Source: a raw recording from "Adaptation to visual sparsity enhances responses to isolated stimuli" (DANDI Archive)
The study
The authors use two-photon imaging of genetically targeted optic-lobe neurons in living, head-fixed flies viewing light and dark patterns. They ask how motion-vision neurons adapt to stimulus sparsity, that is, whether contrast changes are rare and isolated or dense.

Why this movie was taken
It is one of many recordings across cell types (among them L1, Mi1, Tm3, T4/T5), collected to compare responses to such stimuli. Here Mi1 neurons, ON-pathway (brightening) medulla cells, express GCaMP6f (brighter = more calcium; listed genotype +;UASGC6f;R19F01) in a female Drosophila, 2-7 days old. One plane is shown. Top: fluorescence, fixed contrast, gamma 0.8. Bottom: difference from each pixel's clip median (grey none, white brighter, black dimmer). The clip is one minute, starting 0.9 min into a 7 min recording: 195 frames, each averaging 4 raw frames, about 0.31 s apart at the stated 13 frames/s (the file also carries a conflicting 3). Averaging blurs fast changes. The stimuli and their times are not recorded; scale and orientation are unknown. Background was subtracted and images smoothed; no motion or bleaching was corrected beyond the authors' alignment. Speckle is photon noise; paired black and white edges may be tissue motion; faint stripes may be stray stimulus light.

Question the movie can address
Does Mi1 calcium signal change during this minute, and if so when, where and in what direction?

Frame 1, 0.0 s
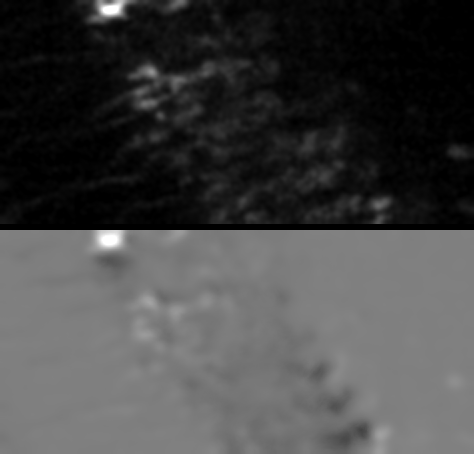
Mi1 neurons repeat across the medulla, one per visual column, each sampling a small patch of the fly's view. From other work, photoreceptors drive L1, which releases glutamate when light dims; this glutamate inhibits Mi1 through chloride channels. Brightening silences L1 and releases Mi1 from inhibition, so Mi1 depolarises, calcium enters, and its cholinergic terminals excite T4 motion detectors. The experiment asks how such cells adjust their responses when contrast changes are rare or crowded; GCaMP6f reports the calcium, a slower proxy for voltage.

Here the Mi1 arbors form a patchy, slanted band of neuropil, with thin neurites running into one side, probably fibres linking to cell bodies or cut arbor processes. Individual columns and layers are hard to assign without orientation. Calcium signal is modest and uneven across the band, with no column standing out as strongly active. Relative to the clip median, the arbors nearest the neurites are brighter and those along the opposite margin dimmer. That could reflect different calcium levels across layers, but the bright structure at the field's edge has a dark partner, as does the far margin, so the tissue has probably shifted from its typical position. One frame cannot show a visual response.

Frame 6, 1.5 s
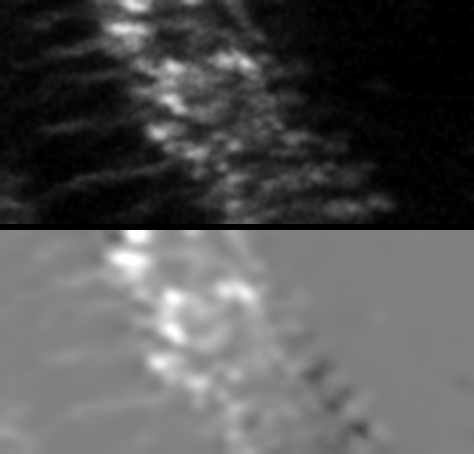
Mi1 calcium may have risen across several neighbouring columns, but tissue movement has not been ruled out. The arbors on the neurite side stay modest until 1.2 s, then brighten sharply and together by 1.5 s, along with the neurites feeding them. Some clumps hold nearly the same positions while brightening, which favours calcium entry, as expected if brightening released Mi1 from L1's glutamatergic inhibition.

The opposite margin behaves differently. A regularly spaced row of swellings there, probably one per column, brightens at 0.6 s, persists mainly in its lower members, then falls below the median as the other arbors brighten. If the neurites are cell-body fibres, this row could be the deep Mi1 terminals, the output to T4. Depolarisation should raise calcium at both ends of a cell, so these opposite changes, with structures reshaping between frames, suggest that movement in depth contributes. With stimulus times unknown, a visual response cannot be assigned.

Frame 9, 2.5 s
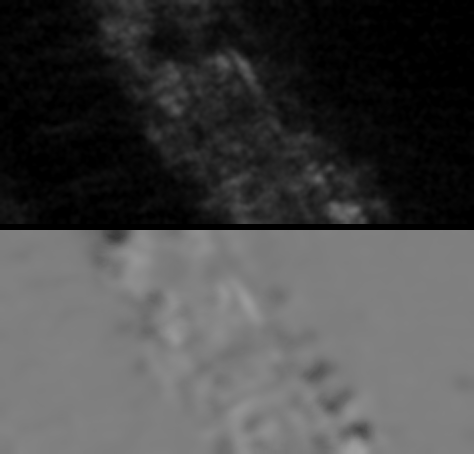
Mi1 calcium probably rose briefly in many columns and then fell, although movement shaped part of what is seen. By 1.8 s the brightening reaches the opposite margin and the lower columns while the neurite-side arbors, already slightly past their peak, stay bright. Both sides then fade at 2.2 s, and by 2.5 s most of the band is dim and close to its median, with the neurites almost gone. Decay within about a second suits a brief depolarisation followed by calcium clearance and GCaMP6f unbinding. Renewed L1 inhibition after dimming could end such a response, but this is a guess without stimulus times.

The lag of about 0.3 s could mean that columns were driven at different moments, or that the plane shifted. The far row's dark spots remain beside bright swellings, so my earlier reading of opposite calcium changes looks weak: those swellings were probably displaced. At 2.5 s the arbors' fine structure also differs, so loss of focus may exaggerate the final drop.

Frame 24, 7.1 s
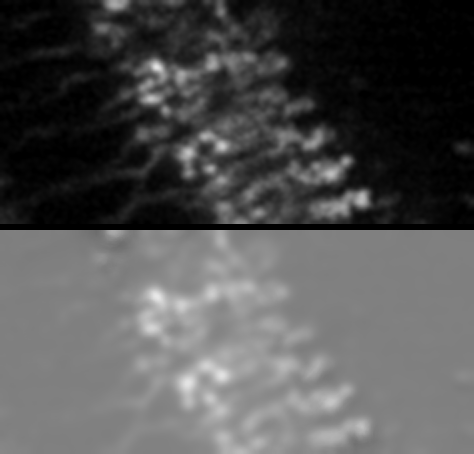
Many Mi1 columns brighten together by 7.1 s, about 5.4 s after the first broad rise, and the change is abrupt. The band's fluorescence nearly doubles within 0.3 s, with M1 arbors, middle arbors and deep ends all gaining while the row of terminals keeps its place. A broad depolarisation, as widespread brightening of the fly's view would cause, explains this better than focus alone, though sharper focus may add to it.

Some earlier events are smaller or doubtful. At 3.1 s one column at the edge of the field looks intense, but the whole neuropil is displaced, so arbors normally at or beyond the edge have moved into view; the same structure returns in the displaced view at 5.2 s. It is not evidence that this column was active alone. By 5.5 s another column lights up in its neurite-side and middle arbors in a nearly typical view, which is better evidence of local activity.

From other work, Mi1 arborises in layers M1, M5 and M9-10, so the neurite-side and middle arbors are probably M1 and M5, the neurites cell-body fibres and the far row deep terminals. The neurites and far row return to nearly the same arrangement at 4.0 and 6.2 s, after different views between, so the tissue shifts back and forth; my earlier reading of the 2.5 s dimming as mainly calcium decay now looks less secure.

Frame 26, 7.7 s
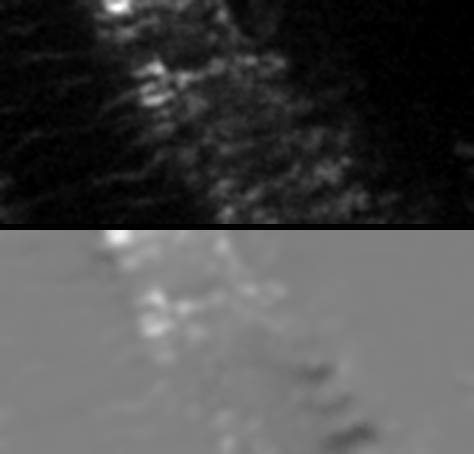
Mi1 calcium falls across most columns after the broad rise, and the fall from 7.1 to 7.4 s is probably genuine. A ring-shaped arbor near the neurites and the deep terminals beside it dim sharply while keeping almost the same shape and place, and the neurites get sharper rather than fainter, so lost focus is a poor explanation. Calcium extrusion and GCaMP6f unbinding can produce a drop this fast once depolarisation ends, perhaps because dimming restores L1's glutamatergic inhibition.

The columns do not act as one. As most fade, the column at the field's edge brightens strongly at 7.4 s and stays high, and nearby neurite-side arbors decline more slowly. Neighbouring Mi1 cells see different patches, so local contrast probably drives them separately, although tissue crossing the edge could exaggerate that patch.

By 7.7 s several deep terminals lie below their median. Calcium may have dropped below its usual level, but the neurites also blur and fade, so movement in depth probably contributes to this later step.

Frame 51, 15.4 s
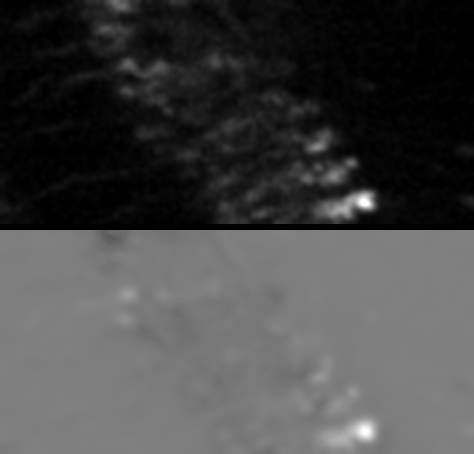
Mi1 cells probably underwent a third broad depolarisation at 13.8–14.2 s, after those at 1.5–1.8 and 7.1 s, and calcium had fallen again by 14.8 s. Many columns brighten at the presumed M1, M5 and deep-terminal levels while the terminals stay roughly where they were at 12.9 s, so a calcium rise explains this better than displacement alone. Upper M1 arbors are brightest at 13.8 s and the lower columns' processes at 14.2 s, as if the drive crossed the columns in that order. Brightening that silences L1 as it passes over the fly's view could cause this. Gaps of about 5.4 and 6.9 s between the three rises hint at a timetable, but three events are few and the stimulus is not recorded.

The bright lowest terminal is weaker evidence of activity. It has nearly the same shape and brightness at 8.9 and 15.4 s, and it blurs away with the whole neuropil at 10.2 s. It may simply hold more calcium or indicator at rest and become visible when the tissue returns to that plane. The edge column is dim in both matching views and intense at 10.2 s, so its brightness depends at least partly on tissue position.

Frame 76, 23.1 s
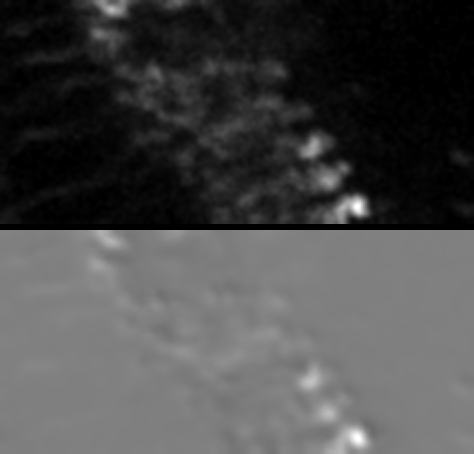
Mi1 cells probably depolarise together again at 19.4 s, about 5.4 s after the rise near 14 s. M1 and middle arbors in upper and lower columns brighten to roughly twice their earlier level, then fade by 20.0 s. The row of terminals is nearly in place at 19.1 and 19.4 s, so calcium entry is a better explanation than displacement, although the plane has shifted a little and the later fall coincides with blur. The lower terminals do not gain, unlike the arbors above them.

Deep terminals show the opposite balance around 17.8 s, when several are bright and M1 and M5 arbors stay dim. By 23.1 s nearly the same row lies in the same places, yet the upper terminals are clearly dimmer while the lowest stays about as bright. A change of plane would hardly dim some neighbours and spare another, so this looks like column-by-column calcium, as expected if each Mi1 follows contrast in its own patch of view. Calcium may also be handled differently in each compartment, but a tilted plane could instead sample different cells at each depth.

A pair of M1 arbors also brightens alone at 18.8 s. Movement dominates other steps: at 16.6 and 21.8 s the terminals blur or reshape and the edge column changes abruptly, so those dips are not evidence of inhibition.

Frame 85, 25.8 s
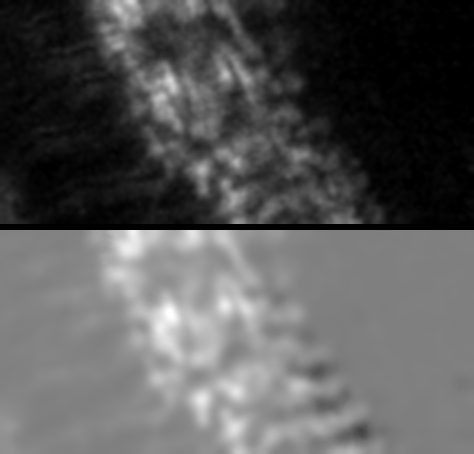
Mi1 neurons probably depolarise broadly again at 25.8 s, though the neuropil moves at the same moment. The whole band's fluorescence more than doubles within 0.3 s, about 6.4 s after the previous broad rise, which continues an alternation of roughly 5.4 and 6.5–7 s gaps. Movement would have to bring much more bright tissue into the plane to do this, and on the same timetable. Terminals give way to dark gaps, neurites nearly vanish and arbors smear into streaks, so the size of the rise and its place in any one cell remain uncertain.

Before this, calcium probably rose in several lower columns by 24.9 s, then fell sooner in the presumed M1 arbors than in the deep terminals. Between 24.9 and 25.2 s, a ring-shaped arbor and its M1 neighbours dim sharply while the terminals keep their places and brightness. M1 may clear calcium faster or lose its drive sooner, but the tilted plane may not join the two ends of one cell.

Terminals also differ by column. From 23.4 to 24.9 s, in nearly matching views, the middle one brightens while the one above it weakens slightly, fitting local contrast. The lowest dims by 24.0 s while that upper neighbour stays bright, so my reading of it as steadily bright looks less secure.

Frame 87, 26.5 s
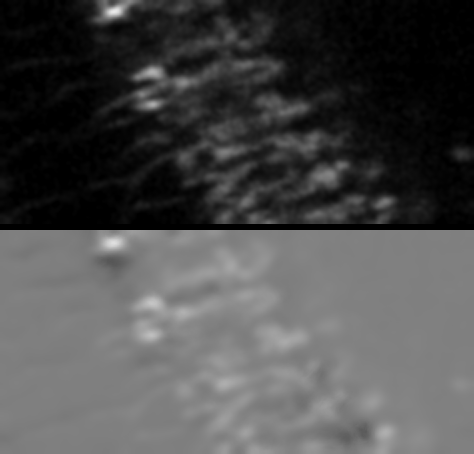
Mi1 calcium is probably falling after the broad rise at 25.8 s. The band's total fluorescence drops by nearly half in 0.7 s, close to the pace of the earlier falls, and at 26.2 s the arbors are back near their usual place yet still about twice as bright as usual, so calcium had truly been high. The size of the first step, from 25.8 to 26.2 s, is uncertain because smeared arbors give way to a different view. From 26.2 to 26.5 s the layout is better matched, and most middle arbors and several deep terminals dim, as calcium extrusion and GCaMP6f unbinding would produce. A pair of M1 arbors stays bright and becomes more compact, which could be lasting local activity or sharper focus.

As the tissue settles, the Mi1 cells show their columnar form: fine neurites enter on the M1 side, and thin processes cross the band toward the deep terminals. This supports the earlier layer assignment and weakens my worry that the plane never joins the two ends of a cell, although no single cell can be traced throughout. The lowest terminal's dark partner shows that displacement from its usual position persists, so its dark area is not evidence of inhibition.

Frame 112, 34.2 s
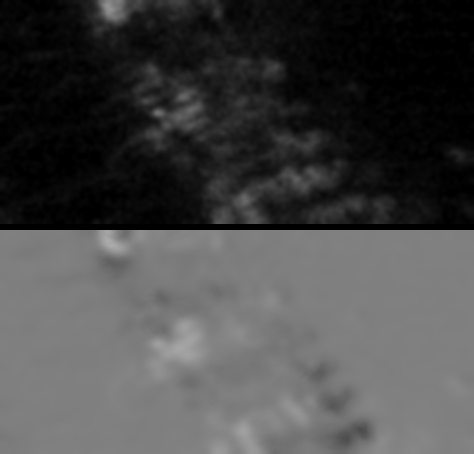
Mi1 cells probably depolarise broadly once more at 31.4 s, about 5.5 s after the rise at 25.8 s. Lower-column processes and deep terminals are already bright at 31.1 s; by 31.4 s the ring-shaped and upper M1 arbors and the middle arbors have more than doubled, while the lowest terminals dim slightly. Columns therefore seem to be driven in sequence, from lower to upper, as a bright pattern crossing the fly's view could do. The neuropil smears along the band at 31.7 s, so the start of the decay cannot be followed cleanly, but by 32.9 s the band has returned near its usual level.

Before this, deep terminals gained calcium in several lower columns by 30.2 s. In similarly placed views at 27.7 and 30.2 s, the third and fourth terminals brighten while the uppermost nearly disappears. Opposite changes in neighbours fit columns following separate patches of view, although small shifts in depth may exaggerate them. M1 and M5 arbors stay comparatively dim at both moments, repeating the 17.8 s pattern. The lowest terminals are still bright at 32.3 s and dim in place by 32.9 s.

At 28.9 s the neuropil dims and blurs through movement. At 34.2 s a cluster of M1 arbors brightens while most terminals are below median, but the neurites have faded and the arbors changed shape, so this is not proof of a calcium rise there or inhibition at the terminals.

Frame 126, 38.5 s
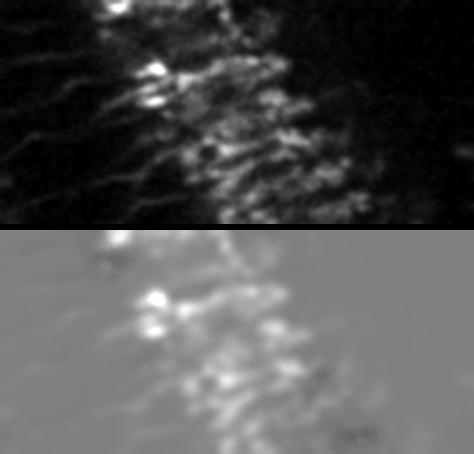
Mi1 calcium probably rises in different columns and layers at different times, ending in a broad increase by 38.5 s. The views at 34.8 and 36.9 s match closely, down to the neurites, yet a ring-shaped M1 arbor is bright only in the first, while the lowest deep terminals become intense in the second. Those terminals fade nearly in place by 37.8 s, so local calcium changes explain this better than displacement; the ring and the terminals probably belong to different columns, driven by separate patches of view.

At 38.5 s M1, middle arbors and upper terminals brighten together, and one column lights up almost continuously across the band, as depolarisation spreading through a whole cell would produce. The lowest terminals keep their places but do not join in, which weakens my idea that terminals simply take in or hold more calcium. The edge column and neurites have shifted since 37.8 s, so newly sampled arbors may exaggerate the rise. The blurred dip at 36.3 s is probably movement, not inhibition.

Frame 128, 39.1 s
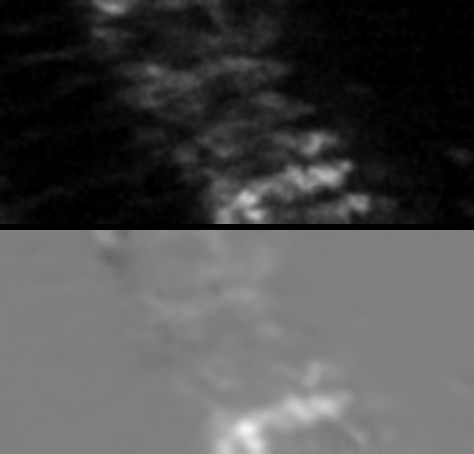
Mi1 activity has probably moved from upper columns to a lower one. By 39.1 s one lower column shines almost continuously from its neurite-side arbors to its deep terminal, as depolarisation of a whole Mi1 cell would produce, though adjacent cells could be joined in this view. The upper column that lit up across the band at 38.5 s is now close to its median while keeping much of its outline, and the bright M1 pair beside it has faded. Brightening in one patch of view as another dims could cause this exchange.

The medulla also moved: at 38.8 s the whole neuropil blurs and the deep terminals give way to dark gaps, so that drop is not inhibition. The neurites remain faint at 39.1 s, so imperfect refocusing probably exaggerates the upper columns' fall. Defocus alone would not brighten the lower column, but a tilted plane could have brought more of it into view. Its neurite-side end already stands out through the blur at 38.8 s, which favours calcium entry, but does not show which end rose first.

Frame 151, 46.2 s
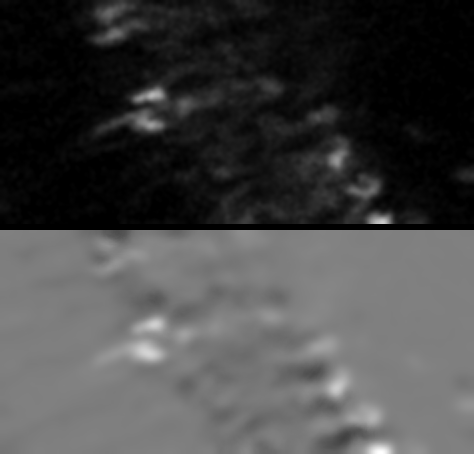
Mi1 neurons probably underwent another broad depolarisation by 43.7 s, and calcium fell across the band by 44.9 s. M1, middle arbors and deep terminals all brighten at 43.7 s, then dim while keeping nearly the same arrangement and fine outlines, so calcium clearance after drive ends explains most of this drop better than movement. Dimming that restores L1's inhibition could end the response, but stimulus times are unknown.

Before that, columns act separately. The lower column lit at 39.1 s fades by 40.3 s as its terminal stays in place and the neurites sharpen, which supports genuine activity there. Several terminals brighten by 41.5 s; at 42.5 s the lowest intensifies while the one above it weakens, as different patches of view could cause.

By 46.2 s the neuropil has shifted: the terminals sit farther out, with dark partners. An M1 pair shines, one member joined to a neurite, which supports the cell-body-fibre assignment, but the new view prevents calling this a calcium rise.

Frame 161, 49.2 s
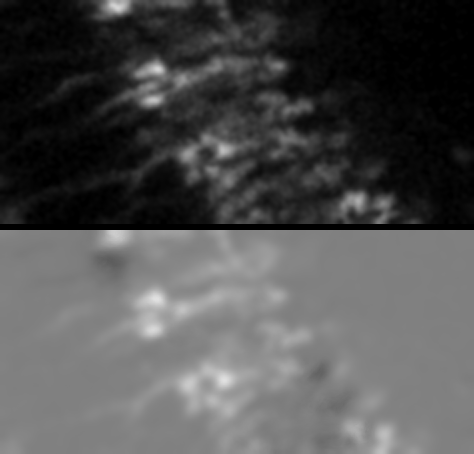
Mi1 calcium probably moves from column to column along the deep terminals. All the terminals brighten by 46.8 s, but the tissue returns to its usual position in the same step, so only the later changes are well matched. Between 47.1 and 47.7 s the two uppermost terminals fade and the third brightens in place, while the fourth dims slightly. Opposite changes in fixed neighbours fit separate patches of view passing through different contrasts. By 48.3 s the third stays intense and the processes leading toward it brighten too, as depolarisation along a cell would produce, while the lowest has dimmed.

The view at 48.6 s partly repeats that of 46.2 s, with the same curved terminal and bright M1 pair, so tissue position contributes to that pair's brightness.

By 49.2 s a broad depolarisation has probably begun, about 5.5 s after the last. M1 arbors, including a ring-shaped one joined to a neurite, and middle arbors reach about twice their level of the preceding seconds, and their layout closely repeats that of the broad rise at 38.5 s. The plane was displaced at 48.9 s and most terminals have left it at 49.2 s, so the exact size of the step is uncertain and the terminals' loss is not inhibition.

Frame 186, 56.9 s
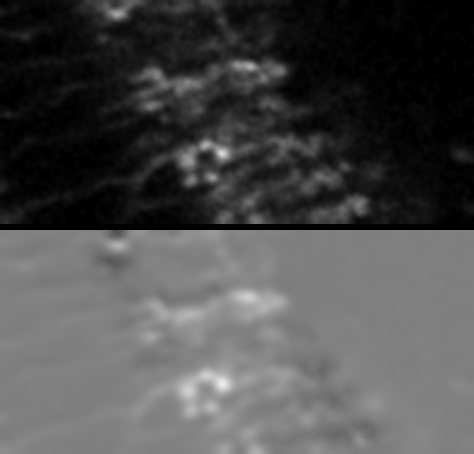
Mi1 cells have probably switched from brief shared rises to sustained activity. The rise that began at 49.2 s peaks by 49.8 s, but calcium does not fall back as it did each time before: through 56.9 s the band stays well above its earlier resting level, mostly about 1.7 times its typical brightness of the first 49 s. M1 and middle arbors carry most of the gain; the third and fourth deep terminals gain little on average, which could be a difference between compartments or a plane that misses their deep ends. The tissue is also steadier now, but similar views at 44.6 and 56.0 s differ about twofold in brightness, so better focus alone cannot explain the gain. Longer-lasting or denser contrast in the fly's view could maintain it, which is a guess.

Within this raised state columns take turns. By 52.9 s, processes and terminals of the lower columns are bright while the upper columns are dim. By 54.5 s most columns are bright. By 55.4–55.7 s an upper column's M1 pair and middle arbors become intense while the lower columns fade, opposite changes that movement alone explains poorly. Separate patches of view brightening in turn could drive this.

By 56.9 s the pair has dimmed, probably as calcium clears, although the plane has shifted too: the ring-shaped arbor and its neurite return much as at 49.2 s, so the ring's reappearance alone is not proof of activity.

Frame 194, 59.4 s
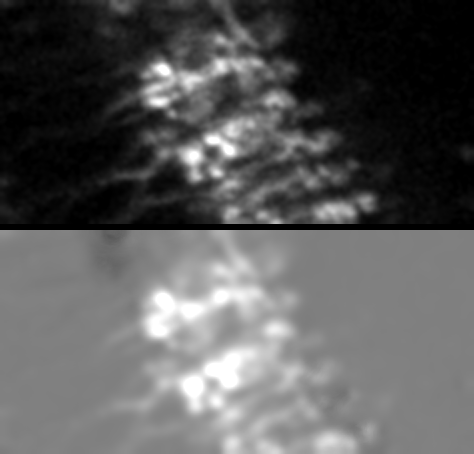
Mi1 neurons end the minute with what is probably another broad depolarisation, added to calcium that has stayed high since 49.2 s. From 58.5 to 59.4 s the ring-shaped M1 arbor brightens in steps while keeping its outline, most sharply after 59.1 s. In that last step the upper M1 pair, already bright since 57.8 s, intensifies, and middle arbors between M1 and the terminals fill in, so the whole band gains nearly half again in 0.3 s. Calcium entry explains this better than refocusing, because the outer neurites fade as the arbors brighten. Some movement remains, as the edge column drops out of view after 58.5 s.

Columns do not rise equally. The lowest column's processes near its terminal brighten by 59.1 s, before the widest rise, while several neighbouring deep terminals stay near or below their median. Separate patches of view could drive this, but the plane may miss the deep ends of the active cells.

The ring's near-disappearance at 57.8–58.2 s is not clear inhibition, since its neurite also changes course. This rise comes about 10 s after the sustained activity began and falls outside the 5–7 s alternation of the earlier broad rises, so it may have a different cause.

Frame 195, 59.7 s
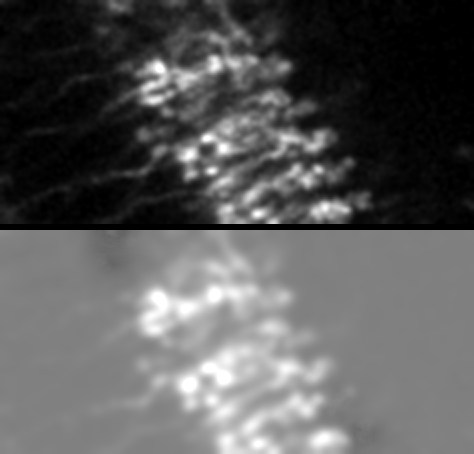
Mi1 calcium stays high in most columns, and the broad activity probably now includes more of the lower columns and deep ends. The third and fourth deep terminals, near or below their median at 59.4 s, brighten by 59.7 s together with the processes leading toward them, while the ring-shaped M1 arbor and upper M1 pair dim slightly but keep their outlines. Columns driven at different moments by separate patches of view, or calcium lasting longer at the terminals, could produce this.

The neurites also sharpen and the neuropil shifts slightly toward them, so better focus probably exaggerates the terminals' gain. It would not readily dim the M1 arbors, which hints that calcium has begun to fall there, though the drop is small and single-step. The terminals' earlier weakness now looks more like a poor view or a delay than inactivity. The clip ends before this rise decays, so its duration remains unknown.

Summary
Each Mi1 neuron serves one medulla column. In other work, brightening silences L1, lifting its glutamatergic inhibition so that Mi1 depolarises, admits calcium and excites T4; activating L1 hyperpolarises Mi1 and lowers its calcium (PMC6079023). Here the presumed cell-body fibres enter beside probable M1 arbors, and processes cross the band toward probable deep terminals.

Mi1 calcium probably rose across many columns at 1.5–1.8, 7.1, 13.8–14.2, 19.4, 25.8, 31.4, 38.2–38.5 and 43.7 s, about doubling at most of these and fading within about 1–2 s. The gaps alternate between roughly 5.4 and 6.5–7 s. A ninth rise at 49.2–49.8 s did not fade: the band stayed near 1.7 times its earlier level, and a further rise at 59.4–59.7 s had not decayed when the clip ended.

Columns also behaved separately: neighbouring terminals changed oppositely at 47.1–47.7 s, and activity probably passed from lower to upper columns at 52.9–55.7 s. The medulla moved repeatedly before 49 s, as in the displaced view at 46.2 s, so many dips and reappearances are not calcium changes.

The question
Yes, with limits. Mi1 calcium very probably changes in three ways: brief broad rises on a regular timetable, a lasting increase from 49.2 s, and local changes in single columns. Similar views at 44.6 and 56.0 s differ about twofold in brightness, and the falls at 7.1–7.4 and 43.7–44.9 s occur with arbors in place. The rises reach M1 and middle arbors most reliably; deep terminals often do not join. Mi1 cells in two other flies of this study show the same alternating gaps, and one of them, whose tissue hardly moves, also follows the rises with about 30 s of raised activity. Shared timing makes visual drive likely, although the stimulus is not recorded. Exact sizes are uncertain where tissue shifts, no frame establishes inhibition below rest, and adaptation to sparsity cannot be judged.

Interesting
Successive broad rises may cross the columns in opposite directions: lower columns lead at 31.4 s and upper ones at 38.5 s. In the two other flies the order reverses almost every time. A bright edge sweeping back and forth over the retinotopic columns would do this. I am fairly confident of the alternation there, less so in this moving tissue. Stimulus records and receptive-field maps would settle it.

After 49.2 s calcium stays high but columns stop rising together; upper M1 arbors and lower-column processes tend to alternate. A switch from isolated to denser contrast is my guess, with moderate confidence in the change and low confidence in its cause. Presenting sparse and dense patterns in known order would test it.

Deep terminals and M1 arbors sometimes part ways: terminals are bright alone at 17.8 and 30.2 s, and M1 dims first at 24.9–25.2 s. Calcium may be controlled locally by different channels, clearance or synaptic input, but the plane may join different cells. My confidence is low to moderate. Sparse labelling, fast volumetric imaging and a voltage indicator could test it.

